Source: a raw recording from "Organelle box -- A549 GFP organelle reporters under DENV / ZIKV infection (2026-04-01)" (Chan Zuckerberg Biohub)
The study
Live A549 human lung adenocarcinoma cells, each well carrying one GFP-tagged organelle marker (SEC61B, TOMM20, EEA1 or CLTA), are imaged in 3D every 6 h on a spinning-disk confocal, uninfected or with Dengue or Zika virus, in two replicate wells each.

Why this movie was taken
It is one of 17 Zika-condition fields (wells D5, D6) with this marker, collected alongside Dengue (D3, D4) and uninfected (D1, D2) fields for comparison; it was not chosen for what it shows. Left: GFP-tagged CLTA, marking clathrin-coated vesicles, as a maximum projection that may not span the whole cell depth, reduced in size, gamma 0.7, fixed contrast; the brightest parts can saturate. Right: label-free phase reconstructed from brightfield, one plane. 0.352 µm per pixel. Only 4 frames, at 0, 6, 12 and 18 h after the first; filming began a few hours after virus was added, exact delay and dose not given. No channel reports which cells are infected, and the archive's predicted nucleus and membrane channels are not shown. Cells can move, divide or detach unseen between frames. Bleaching, drift and focus are uncorrected. Fields of one well may overlap and are not independent replicates.

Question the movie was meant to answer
Do the CLTA signal, cell shape or cell number change over 18 h in a Zika-virus well, and does any change differ from that in uninfected wells?

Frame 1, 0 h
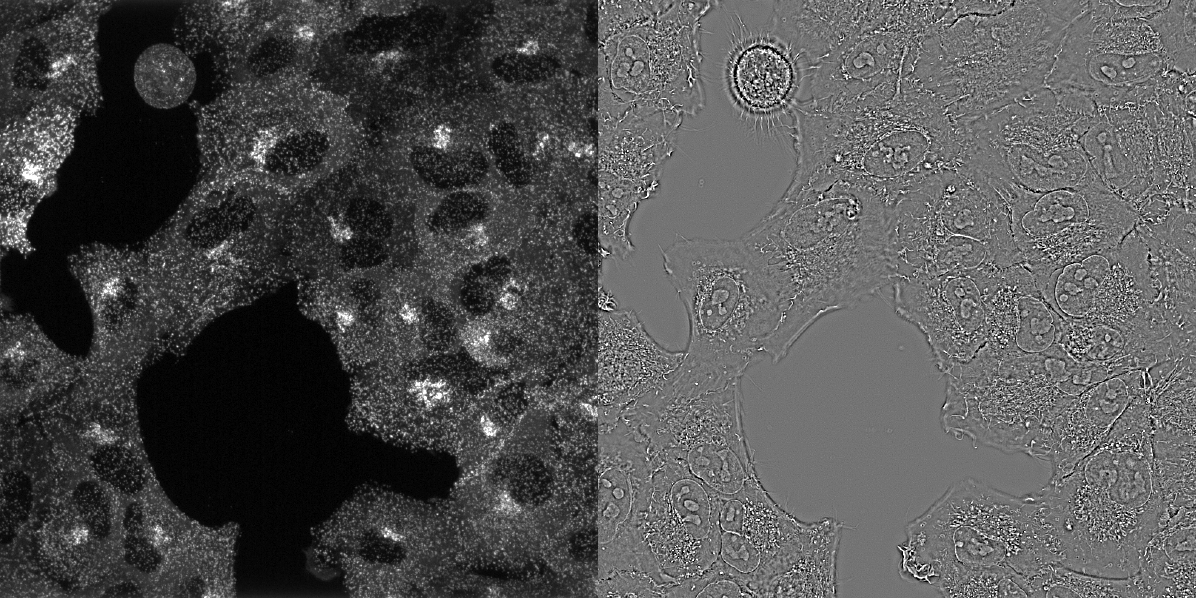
These A549 cells form a spread epithelial sheet in which clathrin works at two main sites. At the plasma membrane, triskelia of heavy and light chains assemble into coats that bend membrane into endocytic vesicles. At the trans-Golgi network and endosomes, they help sort cargo such as lysosomal enzymes. GFP-CLTA shows both pools: scattered puncta, probably mostly coated pits and vesicles, and a dense cluster beside most nuclei, where the Golgi normally sits. The haze between them is probably unassembled clathrin. Nuclei exclude it, and the puncta over them probably lie on membrane above or below.

Other work shows that Zika commonly enters by clathrin-mediated endocytosis, then replicates on ER membranes and can cause vacuolation, rounding and death. Since virus was added hours ago, much first-round entry may be over, so the series mainly tests later effects on trafficking and survival.

For now the sheet looks healthy: cells are flat, with clear nuclei and nucleoli, and thin margins border cell-free gaps. CLTA brightness differs between neighbours, perhaps through expression or thickness. One cell at a gap has rounded up, its clathrin diffuse without a bright cluster; fine radial fibres suggest retraction. It could be mitotic or dying, and nothing here identifies infected cells.

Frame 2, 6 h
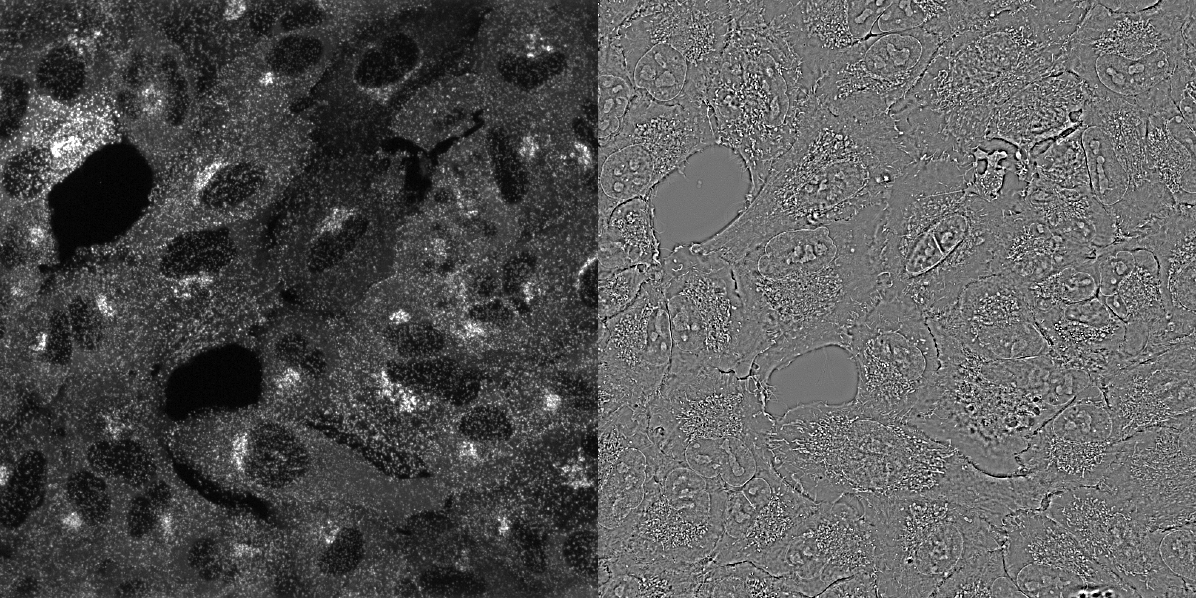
The sheet is closing its gaps: over 6 h the cell-free area has fallen from about 22% to 5% of the field, leaving two small openings. Two cells recognisable beside the upper gap have moved roughly 15-25 µm into it while keeping their clathrin cluster beside the nucleus. Closure probably combines crawling, spreading and division, so these cells are still motile and adherent, with no visible net loss. Two neighbouring nuclei with a cell border between them and clusters on their outer sides, where one nucleus lay before, suggest a division between frames. The rounded cell is gone as such; flat cytoplasm occupies its place, but whether it divided and respread or detached is unknown.

CLTA puncta and juxtanuclear clusters persist in most cells, so coat assembly has not obviously collapsed. One cell beside the former gap has gained coarse granules or vacuoles; its clathrin cluster was already bright and loose at 0 h, so only the granules are new. Forked slits have opened within the formerly continuous sheet, beside crumpled cell material, suggesting local retraction. Two dim strips farther down lie along the former gap and still carry CLTA, so they are probably thin spreading margins, not tears. Granules and retraction could be early viral damage or ordinary stress. Gap narrowing needs no virus: three uninfected fields also narrowed theirs over these 6 h.

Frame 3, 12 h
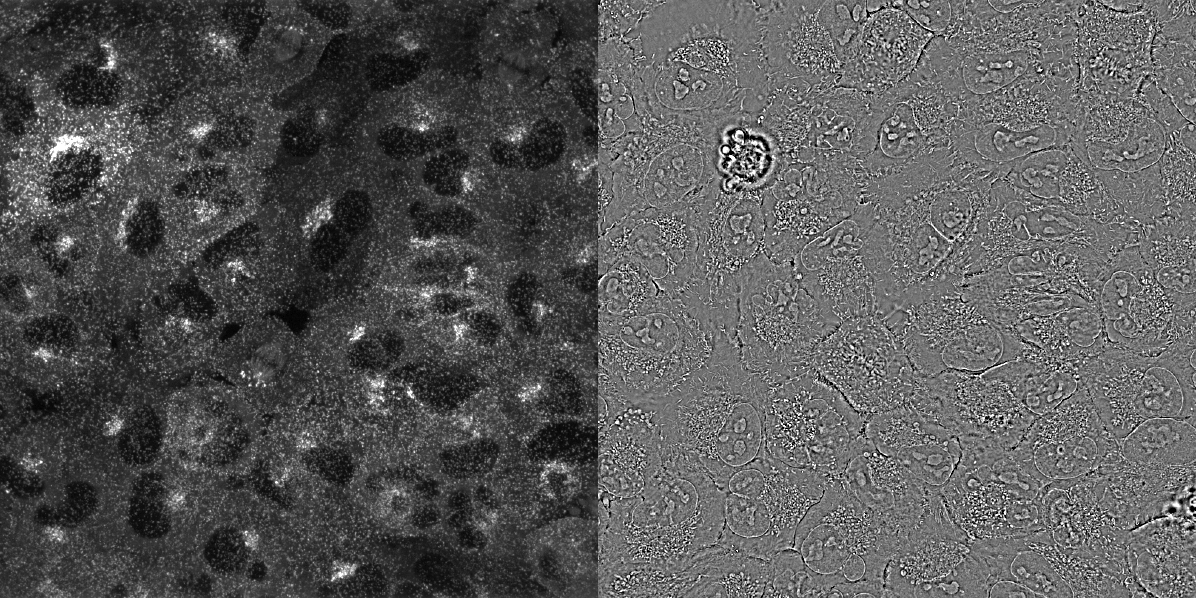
The sheet has almost sealed and is dividing at several places. The upper opening has closed, the lower one is reduced to small clefts between cells, and the forked slits and crumpled material of 6 h are gone, so that retraction was local and reversible rather than the start of sheet-wide damage.

Three cells are probably in or near metaphase: one beside the former lower gap and two near the upper edge of the field. In each, CLTA forms a faint, striated spindle shape, crossed by a dark band, probably the chromosome plate, that is least distinct in one of them; phase shows no interphase nucleus, and bright puncta gather near one pole in place of an ordinary juxtanuclear cluster. In other work, GFP-tagged CLTA sits on the metaphase spindle and pulling it away prolongs mitosis (PMC7875487); clathrin there joins TACC3 and ch-TOG to crosslink kinetochore microtubules (PMC4489650). The protein is probably bracing these spindles too.

Interphase cells keep their puncta and clusters, giving no sign that coat assembly has failed, and the cell that gained coarse granules by 6 h is probably still attached and granular. A blebbed, refractile body near the former upper gap is probably a dying or detached cell; CLTA shows no matching bright body, so it may lie outside the projected depth. More refractile material lies at the field's edge beside small, smooth CLTA blebs. Some death alongside growth also occurs without virus, so a Zika effect remains unproven.

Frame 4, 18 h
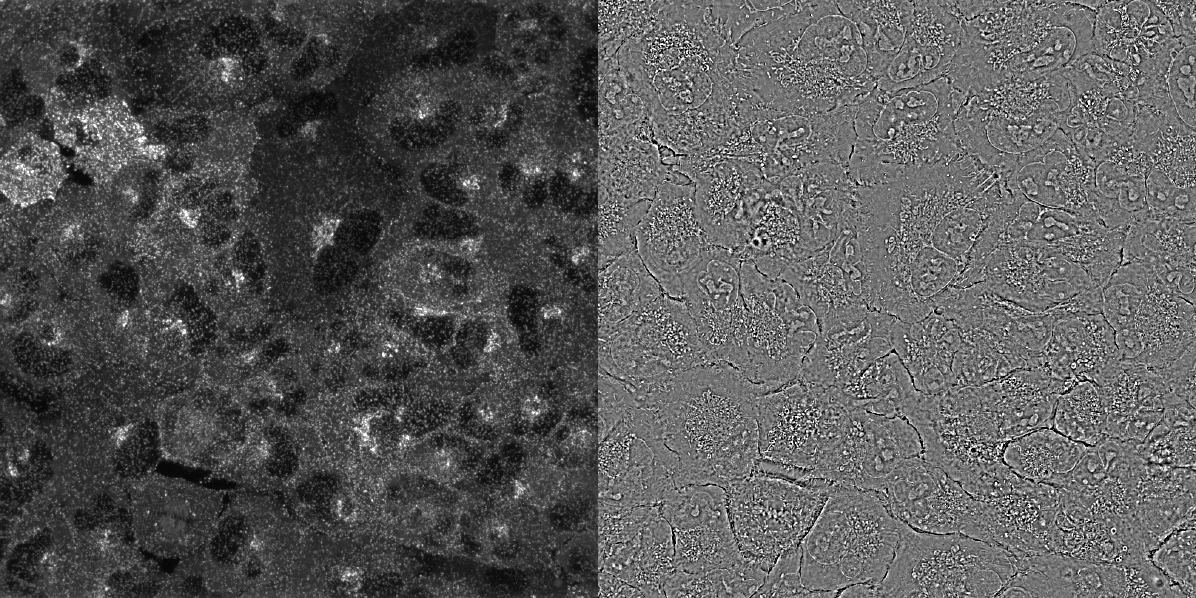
The sheet is still adding cells and now looks tightly packed. The old central clefts have sealed and all three 12 h spindles have gone; a close pair of nuclei near the site of one could be its daughters. A new mitotic cell lies lower in the sheet: faint, striated CLTA flanks a dark central band, probably chromosomes at or near metaphase, and phase shows no interphase nucleus. Fresh cell-free slits border this cell, so mitotic contraction against its neighbours may have opened them. The 12 h spindles had little of this around them, so such slits are not an automatic result of mitosis.

Where the brightest CLTA cell sat, two compact bright cells now flank a narrow cleft. They are probably its daughters, sharing its GFP-CLTA, although division was not seen and their nuclei are obscured by puncta.

The refractile body is gone; two dense granules lie about 30 µm from its place, but nothing shows that they came from it. Puncta and juxtanuclear clusters persist, though clusters are dimmer than at 0 h. Clusters in three uninfected fields dimmed by a similar amount over the same 18 h, so this is no sign of Zika; bleaching, focus or crowding could each contribute. Over 18 h this field shows growth without clear Zika damage, and infection of these cells remains unknown.

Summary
A549 cells use clathrin coats to take up cargo at the plasma membrane and sort it near the Golgi. GFP-CLTA marks puncta and juxtanuclear clusters consistent with these pools throughout. At 0 h the sheet had broad gaps (about 22% of the field) and one rounded cell. By 6 h cells had moved into the gaps, leaving two small openings; slits had opened at one place beside crumpled material, and one cell had gained coarse granules or vacuoles. By 12 h one opening had sealed and the other was reduced to small clefts, the slits had gone, three cells carried CLTA on probable mitotic spindles, and a refractile, blebbed body suggested a death or detachment. By 18 h the sheet was tightly packed, with another probable mitosis bordered by new slits, and two bright cells, probably sisters, where the brightest had been. Crawling, spreading and division probably closed the sheet together, while the clathrin system kept its basic layout and its clusters dimmed.

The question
Partly: this field changed over 18 h, but none of the measured changes sets it apart from uninfected wells. An approximate count of nuclei rose by about half here and by roughly 1.3 to 1.6 times in three uninfected fields from two wells, though cells could enter or leave. Gaps shrank in all of them. Puncta density hardly changed. The area of bright clusters fell by about two thirds outside the brightest cell, and by 64-70% in the uninfected fields, so that dimming is not a Zika effect. The granular cell and refractile body stayed isolated. Another field of this same Zika well did show several blebbed, refractile bodies at 18 h, more than the uninfected fields, but one field of another Zika well showed few, so this is only a lead. Infection is unreported and the window may be too early: in one A549 study rounding began about 24 h after infection (PMC9431523), and in another, low-dose Zika did not reduce wild-type A549 confluence over six days (PMC7349056). A weak, late or few-cell effect remains possible.

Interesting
1. CLTA appears on three probable spindles at 12 h and one at 18 h. This fits clathrin's known microtubule-crosslinking role, seen with GFP-tagged CLTA in HeLa cells (PMC7875487). I am confident of mitosis in most, less so of spindle binding rather than excluded vesicles. DNA and tubulin labels, with TACC3 inhibition, would test it.

2. A dim-CLTA cell near the centre probably has two nuclei pressed together. At 0 h two rounded nuclei with their own nucleoli share one clathrin cluster; at 6, 12 and 18 h a sharp line still separates them. It was so before filming, perhaps through failed cytokinesis or fusion. Cells with pressed or multiple nuclei also occur in uninfected fields, so this needs no virus. A DNA and membrane stain in 3D would confirm it.

3. Slits open and reseal: those at 6 h closed by 12 h, and new ones border the mitotic cell at 18 h. A probable mitotic cell in an uninfected field also borders a cell-free opening. Mitotic contraction may strain cell contacts, but the three 12 h spindles had little of this, so the link is tentative. Imaging every few minutes with a junction marker, with and without myosin inhibition, would test it.

